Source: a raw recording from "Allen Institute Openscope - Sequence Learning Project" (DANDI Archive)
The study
Head-fixed mice on a running wheel passively watch three 2 s natural movie clips (A, B, C) while a multi-plane two-photon microscope images four visual cortical areas at two depths each. Random-order sessions come before and after training sessions, in which A-B-C is repeated for 50 min, followed by 20 min of random order. The collection was made to ask whether cortical neurons come to predict a learned sequence, and whether this is common to several areas.

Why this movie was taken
It is one of many recordings, not chosen for what it shows, from a training session with no earlier A-B-C training on record (repeats 446-456 of 500, 45 min in). Awake male mouse 690567, 141 days old, Cux2-CreERT2;Camk2a-tTA;Ai93(TITL-GCaMP6f); anteromedial visual cortex (AM), 289 µm deep. GCaMP6f in upper-layer excitatory neurons brightens when a cell fires. Left: fluorescence. Right: same field as dF/F against each pixel's median in this clip, 0 to +165%; only increases show, and flickering speckle is noise. 142 frames over 59.32 s (about 0.42 s each, 4 raw frames averaged, so fast events blur); 1.21 µm per pixel. Clips run back to back: A starts at 0.8 s, B at 2.8 s, C at 4.8 s, then every 6 s. Running (3 s means) ranges from 0 to 47 cm/s, and is low near 6-9 s and 48-57 s. Motion-corrected by the authors; smoothed; no bleaching correction.

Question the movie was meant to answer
Which cells change in brightness, when, and is there any relation to the clip sequence or to running?

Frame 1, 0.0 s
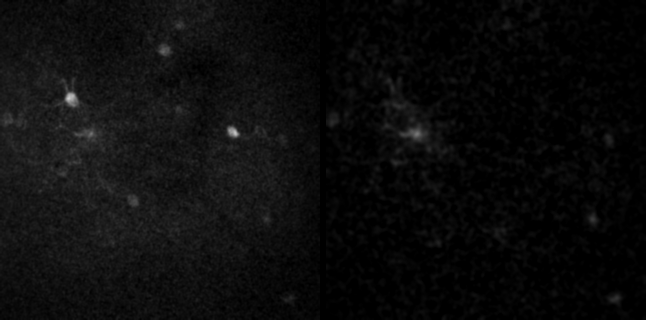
These are excitatory neurons of higher visual area AM, probably in deep layer 2/3 or layer 4 given the depth and the Cux2 driver. They receive input from primary visual cortex, thalamus and other cortical areas, and their gain is known from other work to vary with arousal and locomotion. Spikes open voltage-gated calcium channels, and GCaMP6f brightens as it binds the incoming calcium, then dims over some hundreds of milliseconds as calcium is cleared. The experiment asks whether, after some 445 repeats of A-B-C, firing follows a clip, anticipates the next one, or instead tracks the animal's running.

The first frame falls late in a clip C, and activity is sparse. One neuron is clearly above its own median, with calcium raised in its soma and a short stretch of dendrite; fainter signal lies in processes around it, which may include a neighbour's. A few small cells, including two toward the opposite lower side of the field, are weakly raised. The two brightest somata show little or no increase, so their brightness is near their usual level here, from strong expression, high resting calcium or sustained firing. One frame cannot link any of this to clip C or running.

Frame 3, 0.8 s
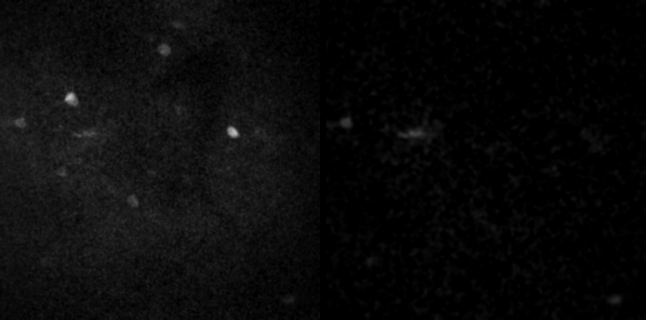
The most active neuron is probably returning toward baseline as clip C gives way to A. Its GCaMP6f signal falls in both soma and dendrite over 0.8 s, which fits calcium being cleared after a burst that began before the recording. The faint processes above it had faded by 0.4 s; two appear to be dendrites of the bright neuron next to it, supporting the earlier suspicion of a neighbour's contribution. Thin dendrites clear calcium quickly because of their high surface-to-volume ratio, but a small shift in focal depth could also hide them and would help explain why the active cell now looks like a narrow streak.

Near the field's edge, beside the weak cell seen at first, a different small neuron brightens with a short process only in the latest frame. This coincides with A's onset, but frame averaging and a single occurrence cannot separate a response to A from late-C or spontaneous firing, or from a depth shift. The corner cell remains weakly raised.

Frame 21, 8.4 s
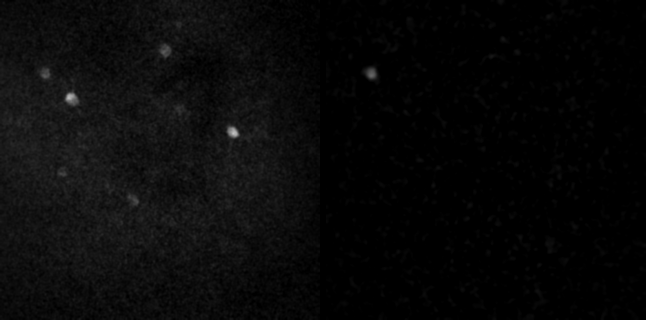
Activity passes from one small group of neurons to another, with no visible field-wide response to the clips. The first active neuron fades through A and is at baseline by 3.4 s, supporting recovery after an earlier burst. A neuron near the upper edge rises with surrounding processes early in B and has faded by 4.6 s. A cell cut by the lateral edge, beside the one raised at 0.8 s, starts at 4.6 s, at the very end of B, and peaks at 5.0 s, just inside C. A faint cell low in the field is also raised late in B, at 4.2 to 4.6 s, and another near the opposite edge briefly in C, at 5.5 s.

The clearest event is a previously dark neuron next to one of the bright somata: it appears by 7.2 s, early in the second A, and is brighter at 8.4 s, late in A. Continued or repeated spiking probably adds calcium faster than it is cleared. The cell was not raised at 2.1 s in the preceding A, which argues against a reliable A response, though a variable one remains possible. Its rise also falls within the slow-running period, so clip, running state and spontaneous firing cannot yet be separated. The two brightest somata stay near their usual level.

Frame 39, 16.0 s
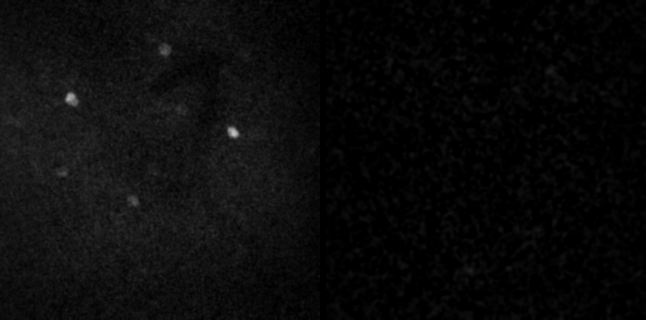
Sparse firing continues to pass between different neurons, and by 16.0 s, in mid-B, almost every cell is back near its usual level. The neuron beside the bright soma stays active into B, is dimmer by 10.9 s and has cleared by 12.2 s. It is not raised at 13.5 or 14.7 s in the third A, so a reliable A response now looks unlikely; its decline as running resumes would fit a running-state influence, but one episode could be spontaneous.

Another neuron, below the bright soma, is already firing at 10.5 s and peaks at 10.9 s, with two weaker ones elsewhere, and all three are at baseline by 12.2 s, suggesting short bursts. C began at 10.8 s, so the strong cell's spikes started late in B, though that alone does not show anticipation of C. A cell beside the upper soma rises early in C, dims, then brightens again at 13.0 s just after A begins, so it fired at least twice. The small cell near the lateral edge that was raised at A's onset at 0.8 s fires again from about 13.0 to 14.3 s, early in A; it missed the A between, so an A drive is possible but unreliable. The quiet at 16.0 s, outside the listed slow periods, argues against running simply recruiting the population.

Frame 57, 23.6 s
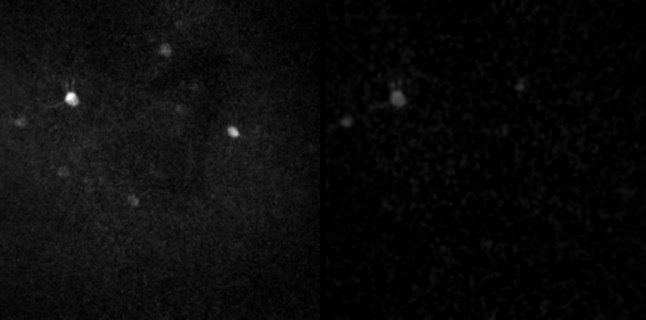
One of the two brightest neurons now fires above its usual level, while the other stays near its own. It gives a small transient at 22.3 s, late in B, falls most of the way back by 23.1 s, then rises abruptly at 23.6 s, about 0.8 s into C, in the soma, two ascending dendrites and a fainter lateral process. The dendrites brighten with their soma, which supports assigning such processes to this cell. Spikes probably spread back into them, although synaptic input could contribute. This cell was not already at its signal ceiling, so sustained maximal firing cannot explain its usual brightness.

The main rise therefore follows C's onset rather than leading it, but the same cell was not raised at 17.2 s, just after the previous B-to-C transition, so neither a reliable C response nor anticipation is shown. A small neuron beside it jumps to about double its usual signal at 18.9 s, right at A's onset, clears by 21.0 s and is active again, more weakly, in C at 23.6 s. It was also raised at the A onsets of 0.8 and 13.0 s, but not in the A at 6.8 s, so an A preference is plausible though neither reliable nor exclusive. A faint cell near the opposite edge fires at 17.2 to 17.7 s, early in C, as it did at 5.5 s. Almost all cells are quiet at 18.5 s. None of these bursts falls in the listed slow-running periods, so slow running is not required.

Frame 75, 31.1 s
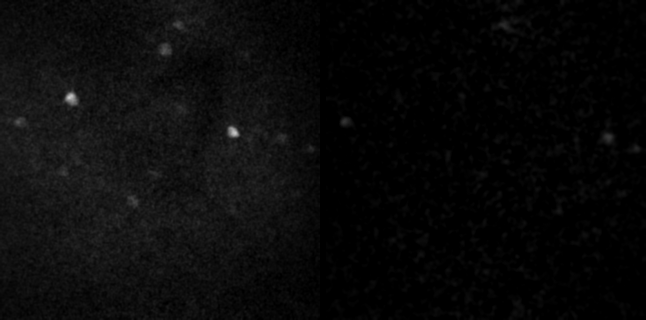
The bright neuron sustains its activity for several seconds instead of firing one short burst. Its soma dims from C into A by 26.1 s, brightens again at 27.3 s in B, then declines to its usual level by 31.1 s. Renewed spiking probably topped up its calcium. Because the raised period spans all three clips, it fits a slow change in excitability or network state better than a response to one clip.

At 29.4 s, about 0.6 s into C, three separated neurons rise within the same time point and are strongest by 29.9 s: the small cell beside the bright one, now much stronger, a cell near the upper edge with surrounding processes, and one at the opposite lateral edge. All are weaker by 31.1 s. Shared input or arousal could have recruited them, but chance overlap remains possible. The small cell was also weakly raised at A's onset at 24.8 s and active in the previous C, yet quiet at 18.5 s in the C before that, so it prefers no single clip reliably. The upper cell was also active at the start of B, at 26.9 s, as it was at 2.9 s. A neuron beside the second bright soma is raised in A near 26 s and again from 29.4 to 32 s, but that second episode already began in C, so it does not support an A response.

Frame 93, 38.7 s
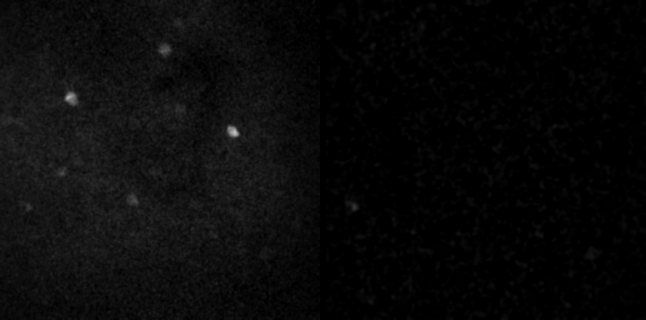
Activity thins out, then passes through a new set of neurons one after another. The cells active around 30 s have almost all cleared by 32.4 s, with only a trace left in the upper-edge cell, and the field is nearly silent in B at 33.7 s. Their brief overlap therefore did not grow into a lasting network state.

The faint cell near the lateral edge fires first, at 35.3 to 35.7 s, about 0.5 s into C. It was raised at the same stage of C at 5.5 and 17.2 s and stayed quiet in the other Cs so far, which makes it a candidate for an unreliable C response. One small neuron then fires late in C at 36.2 s, a second far across the field starts at 36.6 s, at the end of C, and carries on through 37.4 s in A, and a third, close to the first but distinct, fires late in A at 38.7 s, with another weakly raised. Each lasts about 2 s or less, which fits short bursts followed by calcium clearance.

The small cell beside the bright neuron is at most marginally raised in this C, and stays quiet in this A, while the cell beside the second bright soma is quiet at 37.4 and 38.7 s, weakening the hints of preference. These bursts and the lull all fall outside the listed slow-running periods, so running state alone does not separate them.

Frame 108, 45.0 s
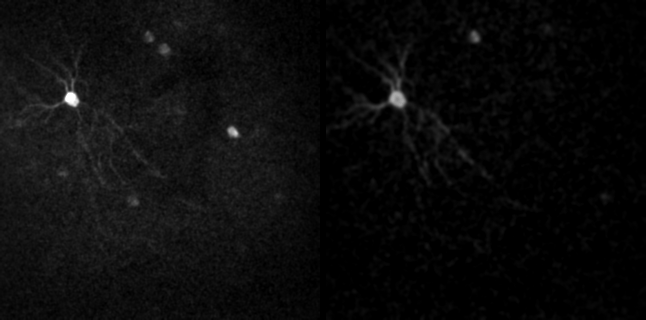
The bright neuron that was active from about 22 to 31 s now fires a much stronger burst. It shows no clear rise at 43.8 s; its thin branches are just visible at 44.6 s, and by 45.0 s GCaMP6f is bright throughout the cell, including long descending branches not seen before. Such an arbor-wide rise fits a rapid burst whose spikes spread back into the dendrites and open calcium channels there. The second bright soma is unchanged, so a focal shift is unlikely to explain it.

B began at 44.9 s, so the first branch signal came at the end of A and most of the rise around the change of clip. Too little time had passed for B to have started it. The same cell was quiet at 39.5 s, early in the previous B, so reliable anticipation of B also looks unlikely.

Before this, the field is nearly silent at 39.5 and 40.8 s, then a central cell is weakly active in C and a distinct neighbour more strongly from 43.3 s, about 0.4 s into A, clearing by 45.0 s. The cell beside the upper soma fires alongside the burst, so shared input is possible. All this precedes the listed slow running.

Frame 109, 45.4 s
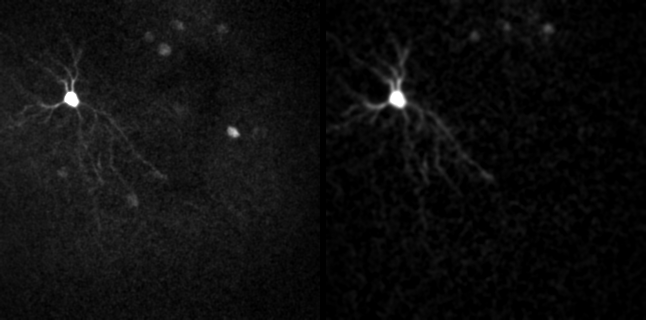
The bright neuron's burst is still building about 0.6 s into B. Its somatic GCaMP6f signal rises from well above its usual level to the top of the dF/F scale, and the dendrites nearest the soma brighten with it, while the distal descending branches, already lit at 45.0 s, gain much less. GCaMP6f is known to peak within roughly 0.1 s of a brief burst, so spiking probably continued into this frame. The larger soma may also fill with calcium more slowly than thin dendrites. Some distal segments vanish as others become continuous, so a slight depth shift prevents any branch-by-branch reading.

Near the upper edge, the cell that fired alongside the burst dims, while two neighbours rise modestly, one of them barely visible before. This overlap could reflect shared input, but the field is not broadly recruited and the second bright soma shows no increase. B may have added drive, but the signal was already high just after its onset.

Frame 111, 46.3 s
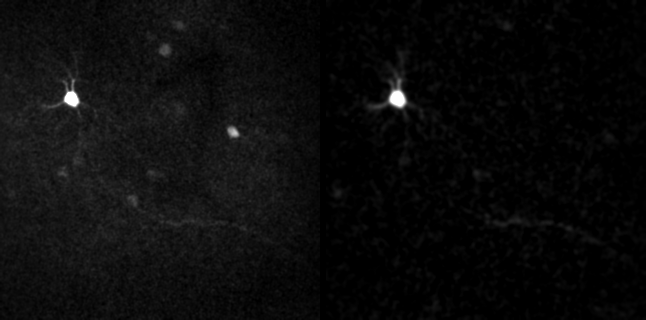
The bright neuron holds a high somatic calcium load late into B while its thin branches empty. Its soma stays at the top of the dF/F scale, so further spiking there would not show. The outer dendrites lose over a third of their signal by 45.9 s and nearly all of it by 46.3 s, while the stems near the soma still hold about half. Faster clearance from thin branches fits this, and could mean that the burst is ending.

A small depth shift may contribute. In the same 0.4 s, the upper cells that rose alongside the burst fade, faint bodies emerge below the neuron, and a long thin process, barely visible before, lights up across the lower field. That process could be a dendrite or axon that became active, perhaps of a cell outside this plane; no active parent soma can be identified. Its appearance is therefore weak evidence for a response to B. The listed slow running has not begun.

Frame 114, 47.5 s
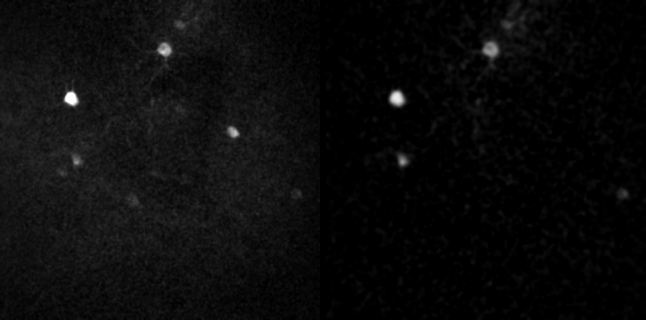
The bright neuron's burst is ending while other cells become active. Its dendrites are nearly cleared by 47.1 s, and at 47.5 s the soma finally drops below the top of the dF/F scale, so calcium removal now outpaces entry. This supports thin branches emptying before the soma. The long process elsewhere stays lit through 46.7 s and is gone by 47.5 s.

A small neuron below the bright one, barely visible at 46.3 s, rises by 46.7 s, just before C, and stays raised. It is the cell that fired strongly at 10.5 to 10.9 s, also from shortly before C into C. Two such bursts are suggestive, but it was silent around the five C onsets in between, so any link to the end of B is unreliable. At 47.5 s, about 0.7 s into C, an upper neuron brightens abruptly with short processes, its darker centre fitting GCaMP6f's exclusion from the nucleus. Signal nearer the upper edge rises with it, in the place of the upper cell of the trio at 29.9 s, though it may partly be this neuron's own ascending process; the other two members of that trio stay quiet, so the same group has not fired again. A faint cell near the lateral edge does rise, at the stage of C where it fired at 5.5, 17.2 and 35.3 s. Four of nine Cs, and no A or B, make it the best candidate so far for a weak C response. Slow running is only about to begin.

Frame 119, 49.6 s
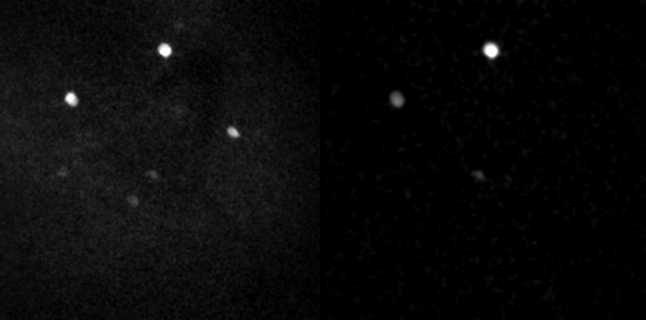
The upper neuron turns its abrupt onset into a strong burst that involves much of its dendritic tree. Its soma reaches the top of the dF/F scale by 48.0 s. Its branches, including long descending ones, are clearest at 48.4 s, late in C, then fade at 48.8 s and are almost gone by 49.2 s, while the soma stays at the ceiling into A. Back-propagating spikes followed by faster clearance from thin branches probably explain this, as in the earlier burst. The dark nuclear centre disappears, probably through display saturation and out-of-focus cytoplasmic light.

The cells active alongside it part ways: the lateral-edge cell clears by 48.0 s and the small neuron by 48.8 s, while the bright neuron keeps declining slowly. Any shared input was therefore probably brief. A central neuron rises weakly around A's onset; it is the cell that fired at 43.3 s, early in the previous A, so two successive As recruited it, though none of the seven before did. The upper burst began just before the listed slow running, whose 3 s averaging leaves their order uncertain; most cells remain quiet.

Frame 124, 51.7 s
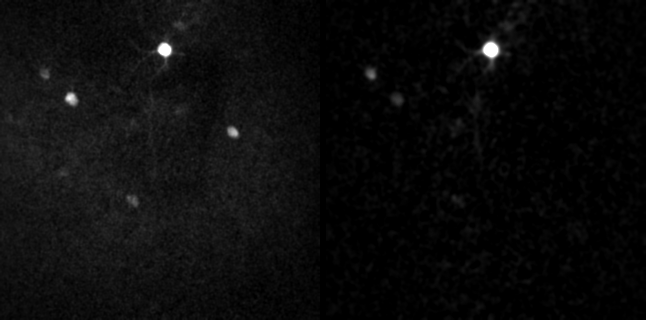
The upper neuron fires a second burst before its first has cleared. Its somatic GCaMP6f signal falls through A and is lowest around 50.9 s, at B's onset. By 51.3 s the soma is already back at the display ceiling with several stems lit, and at 51.7 s, about 0.9 s into B, the stems are clearer. The long descending process relights with it, which supports assigning it to this cell. New spikes probably added calcium and spread back into the branches, although a slight depth change could affect which ones show.

A small cell beside the earlier bursting neuron rises over the same 0.8 s, so shared input or a B drive is possible. The field's near silence at 39.5 s, equally early in B, argues against a reliable B response. This is the cell that fired from 7 to 11 s, and both of its episodes began within the listed slow-running periods. In AM, activity falls on average as mice run faster, with cells of both signs [PMC8967903], so suppression by running is plausible, but two episodes cannot establish it. The central neuron has faded by 50.9 s. The earlier burster is still above its usual level about 6 s after its peak, suggesting slow clearance or continued sparse spikes. The rebound falls in slow running, so fast running is not required.

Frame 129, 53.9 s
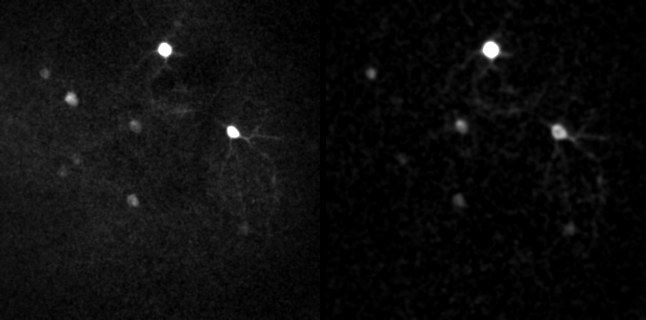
The second bright neuron, near its usual level in every earlier note, now fires its first clear burst. Its soma is hardly changed at 53.4 s, yet by 53.9 s, about 1 s into C, GCaMP6f is raised in a somatic ring and in several branches at once, including long descending ones. Spikes probably spread back through the dendrites within one averaged frame. The weaker centre fits sensor exclusion from the nucleus. This cell, too, was therefore not at its signal ceiling.

The upper neuron's soma stays at the display ceiling while its branches empty by 52.6 s, then relight by 53.4 s, suggesting renewed spiking, though a depth shift could contribute. A second central neuron, above the one active in A, is faint at 52.6 s, just before C, jumps to nearly double its usual signal at 53.0 s, within about 0.1 s of C's onset, and then dims slightly. Its start therefore precedes any visual response to C. A lower cell rises later, the earlier burster has cleared, and the small cell beside it stays active. Shared input during C is possible, but these staggered onsets and the second bright neuron's inactivity in earlier Cs argue against one reliable C response. Slow running evidently does not prevent strong bursts.

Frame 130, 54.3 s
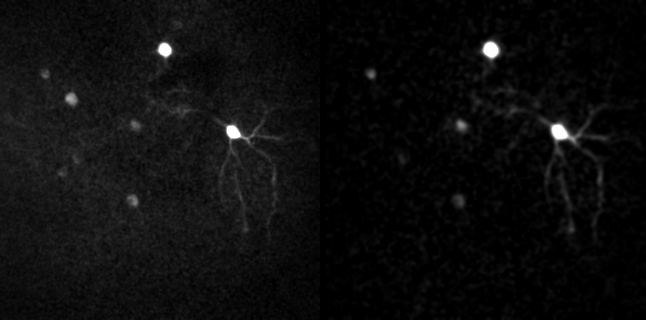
The second bright neuron's burst builds into an arbor-wide event about 1.5 s into C, before A begins. Its soma goes from a ring to the top of the dF/F scale in 0.4 s, and its faint branches become nearly continuous, including three long descending ones and a process reaching toward the upper neuron. Spiking probably continued after 53.9 s, with spikes spreading back into the dendrites, although GCaMP6f's own rise and frame averaging could account for part of the gain. The nuclear centre is now masked, probably by display saturation.

The upper neuron's soma stays at the ceiling while its side branches fade, again fitting faster clearance from thin processes or a slight depth shift. The two arbors converge between the cells, so some fine signal assigned to the upper neuron may belong to its neighbour. The central and lower cells and the cell beside the first bright neuron hold nearly steady, so this strengthening is largely confined to one cell, not a population response to C or anticipation of A.

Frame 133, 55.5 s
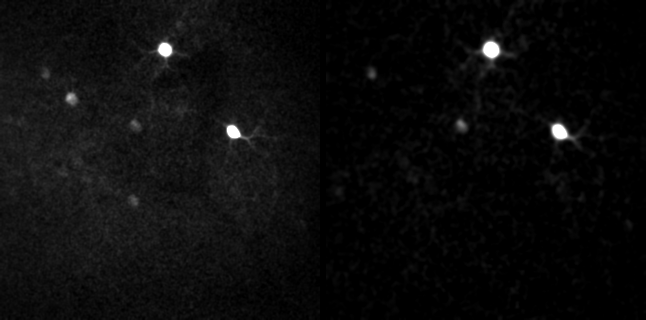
The second bright neuron's burst is probably ending as C gives way to A, while the upper neuron appears to fire again. The second neuron's arbor persists through 54.7 s, thins by 55.1 s and is almost gone at 55.5 s, except for stems near a soma still at the display ceiling. This repeats the order seen in earlier bursts, with thin branches clearing calcium before the soma. The upper neuron changes the other way: its short side stems appear by 55.1 s, about 0.3 s into A, and are clearer at 55.5 s, probably from renewed spiking. A depth shift could exaggerate both changes.

The curved processes between the cells fade with the second neuron, so they are mostly its own; the descending branch that remains probably belongs to the upper one. The upper cell's decline through the previous A argues against a reliable A response. The lower cell clears, the central cell stays raised, and no wider recruitment accompanies A's onset during this slow running.

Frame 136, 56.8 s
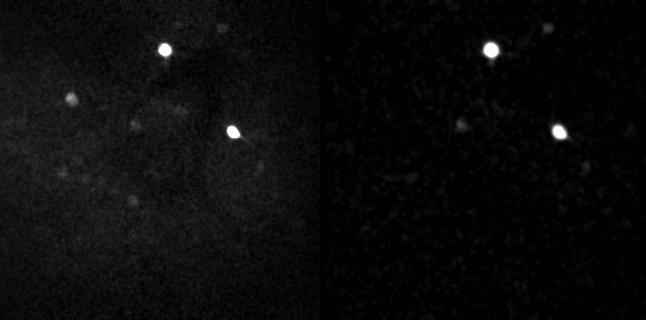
Both strongly active neurons are probably coming off their bursts as A runs into B, with calcium still high in their somata. The upper neuron's side stems fade by 56.0 s, so any renewed firing early in A was brief. The second neuron loses most of its remaining stem signal more gradually. Thin branches again empty before the somata, although the abrupt loss in the upper cell could include a depth shift. Both somata remain at the display ceiling; the saturated area shrinks by a quarter to a third, hinting at hidden decline, but low-rate spiking cannot be excluded.

The cell beside the first bright neuron, active since 51.3 s, clears by 56.4 s, as mean running speed recovers to 16 cm/s. Its burst at 7 to 11 s also faded as running resumed, which strengthens a possible link to running without proving it. The central cell dims steadily through A. A small cell near the upper edge rises weakly at 56.4 s, before B, and persists, while another below the second neuron appears only at 56.8 s, at B's onset. Two faint, staggered rises do not establish anticipation of B, and no wider recruitment appears as slow running nears its end.

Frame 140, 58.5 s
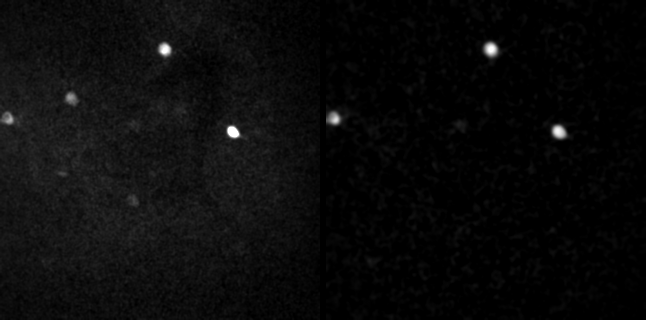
The two strongly active neurons are finally clearing their calcium during B, while a cell at the field's edge starts to fire strongly. The upper neuron loses its last stem signal and both somata dim, dropping below the dF/F ceiling across most of their area by 58.5 s. Their slow decline suggests that little new spiking is offsetting calcium removal.

The edge cell, near the neuron that burst at 45 s, is absent at 57.6 s, visible at 58.1 s and much brighter at 58.5 s, about 0.4 s before C. Spiking probably continued across these frames. This cell fired before: a burst began at 4.6 s, also at the end of B, and a weak rise came at 28.6 s, again late in B. Three late-B onsets in ten repeats recur at one stage of the sequence more than chance timing would predict, and would fit either a late-B response or anticipation of C. The cell showed no clear rise in most other repeats, and strict repetition cannot separate those two readings. Slow running ends near 57 s, but one cell's onset cannot show recruitment by faster running.

The central cell rises again to 57.6 s, so its earlier dimming was followed by new activity, then nearly clears by 58.5 s. The faint signal below the second neuron is gone by 57.2 s and should not count as a B response.

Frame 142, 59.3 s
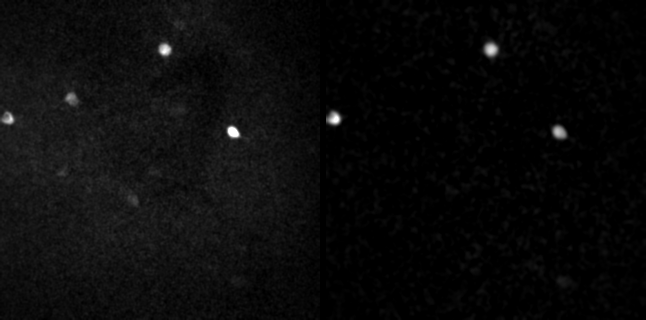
The edge neuron carries its burst across the B-to-C change while the two earlier bursters keep clearing calcium. Its GCaMP6f signal climbs further by 58.9 s, at C's onset, then holds through 59.3 s, so spiking probably continued around the change. Because the rise began before C, C did not start it; its burst at 4.6 s crossed the same boundary, so a late-B response and anticipation of C both remain open.

Both strongly active somata dim stepwise, the second neuron further than the upper one, with no stems relighting. Clearance over seconds is slow for GCaMP6f, so heavy calcium loading or sparse residual spiking probably prolongs it. The central cell reaches baseline, and a faint lower cell appears only at 59.3 s, too weak to count as a C response.

Across this minute, firing is sparse, with occasional overlap between cells and bursts that often outlast a clip. No cell follows A, B or C in every repeat, and the three strongest bursters keep no fixed stage of the sequence. A few weaker cells do recur at one stage, such as the lateral-edge cell early in C in four of the ten Cs that began and ended within the movie or its last frame, and this edge cell late in B in three of ten Bs. Strong bursts occur both within and outside slow running, and the one cell active only around slow running did so just twice.

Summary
Upper-layer excitatory neurons in AM combine visual, thalamic and cortical input with behavioural state. Their spikes admit calcium, which GCaMP6f reports. Firing here was sparse: small groups took turns, with near silence at 16.0, 18.5, 33.7 and 39.5-40.8 s. A neuron beside one bright soma was active from about 7 to 11 s and again from 51.3 to 56 s. The first bright neuron was active from 22 to 31 s, across all three clips, and three separated cells rose together at 29.4 s.

Much stronger bursts came late. The first bright neuron lit its soma and dendrites at 45.0-46.3 s. An upper neuron burst from 47.5 s and rebounded at 51.3-51.7 s, and the second bright neuron's arbor filled at 53.9-54.3 s. Spikes probably spread back into the branches, which cleared before the somata. The last two somata were still clearing at 59.3 s, when an edge neuron, active since 58.1 s, remained bright.

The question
The movie answers partly. It clearly shows which cells brighten and when (29.4-29.9, 45.0-46.3, 48.0-48.4, 53.9-54.3 and 58.5-59.3 s). No cell responded in every repeat, and the three strongest bursters kept no fixed stage of the sequence. Weak, unreliable clip-locking is nevertheless present: about a quarter of the 30 most active sites recurred at the 6 s sequence period, against at most two at other periods. A faint lateral-edge cell fired early in C at 5.5, 17.2, 35.3 and 47.5 s and at no other stage. A faint lower cell rose late in several Bs, and the edge neuron rose late in B at 4.6, 28.6 (weakly) and 58.1 s. A small cell was raised at the A onsets of 0.8, 13.0, 18.9 and 24.8 s, but also in C. Because the order never changes here, a late-B response cannot be told from anticipation of C. A field-wide shift of about 2% also repeats with the sequence, equally in dim and bright regions, so it is probably screen light.

Running remains unresolved. The neuron active at 7-11 and 51-56 s began only in the two slow spells and faded as running resumed, a candidate for suppression by running, which is common in AM [PMC8967903]. Two spells cannot establish it. Two of the largest bursts overlap slow running at 48-57 s, but one began just before it, and the 45.0 s burst preceded it.

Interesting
1. Three neurons gave strong bursts within 10 s, after a sparser first 45 s. This could reflect a shift in arousal or shared drive, or chance clustering. Confidence is low to moderate. Test it with pupil size and running across the session, against time-shuffled activity.

2. Somatic calcium stayed high for seconds while dendrites emptied. Continued sparse spiking, strong calcium buffering or sensor in the nucleus could each prolong it. I am confident of the order and unsure of the cause, because saturation and depth shifts interfere. Test it with unsaturated, full-rate imaging and targeted electrical recording, plus a nuclear marker.

3. Outside its bursts, the first bright neuron grew dimmer through the minute, and this had begun by 35-44 s, before its large burst. The second bright soma held steady until its own burst at 53.9 s, so field-wide bleaching or a shared depth shift is unlikely; falling spontaneous firing after the 22-31 s activity is one explanation. Confidence is low to moderate. Test it by measuring raw traces over longer recordings, with a calcium-independent red marker.

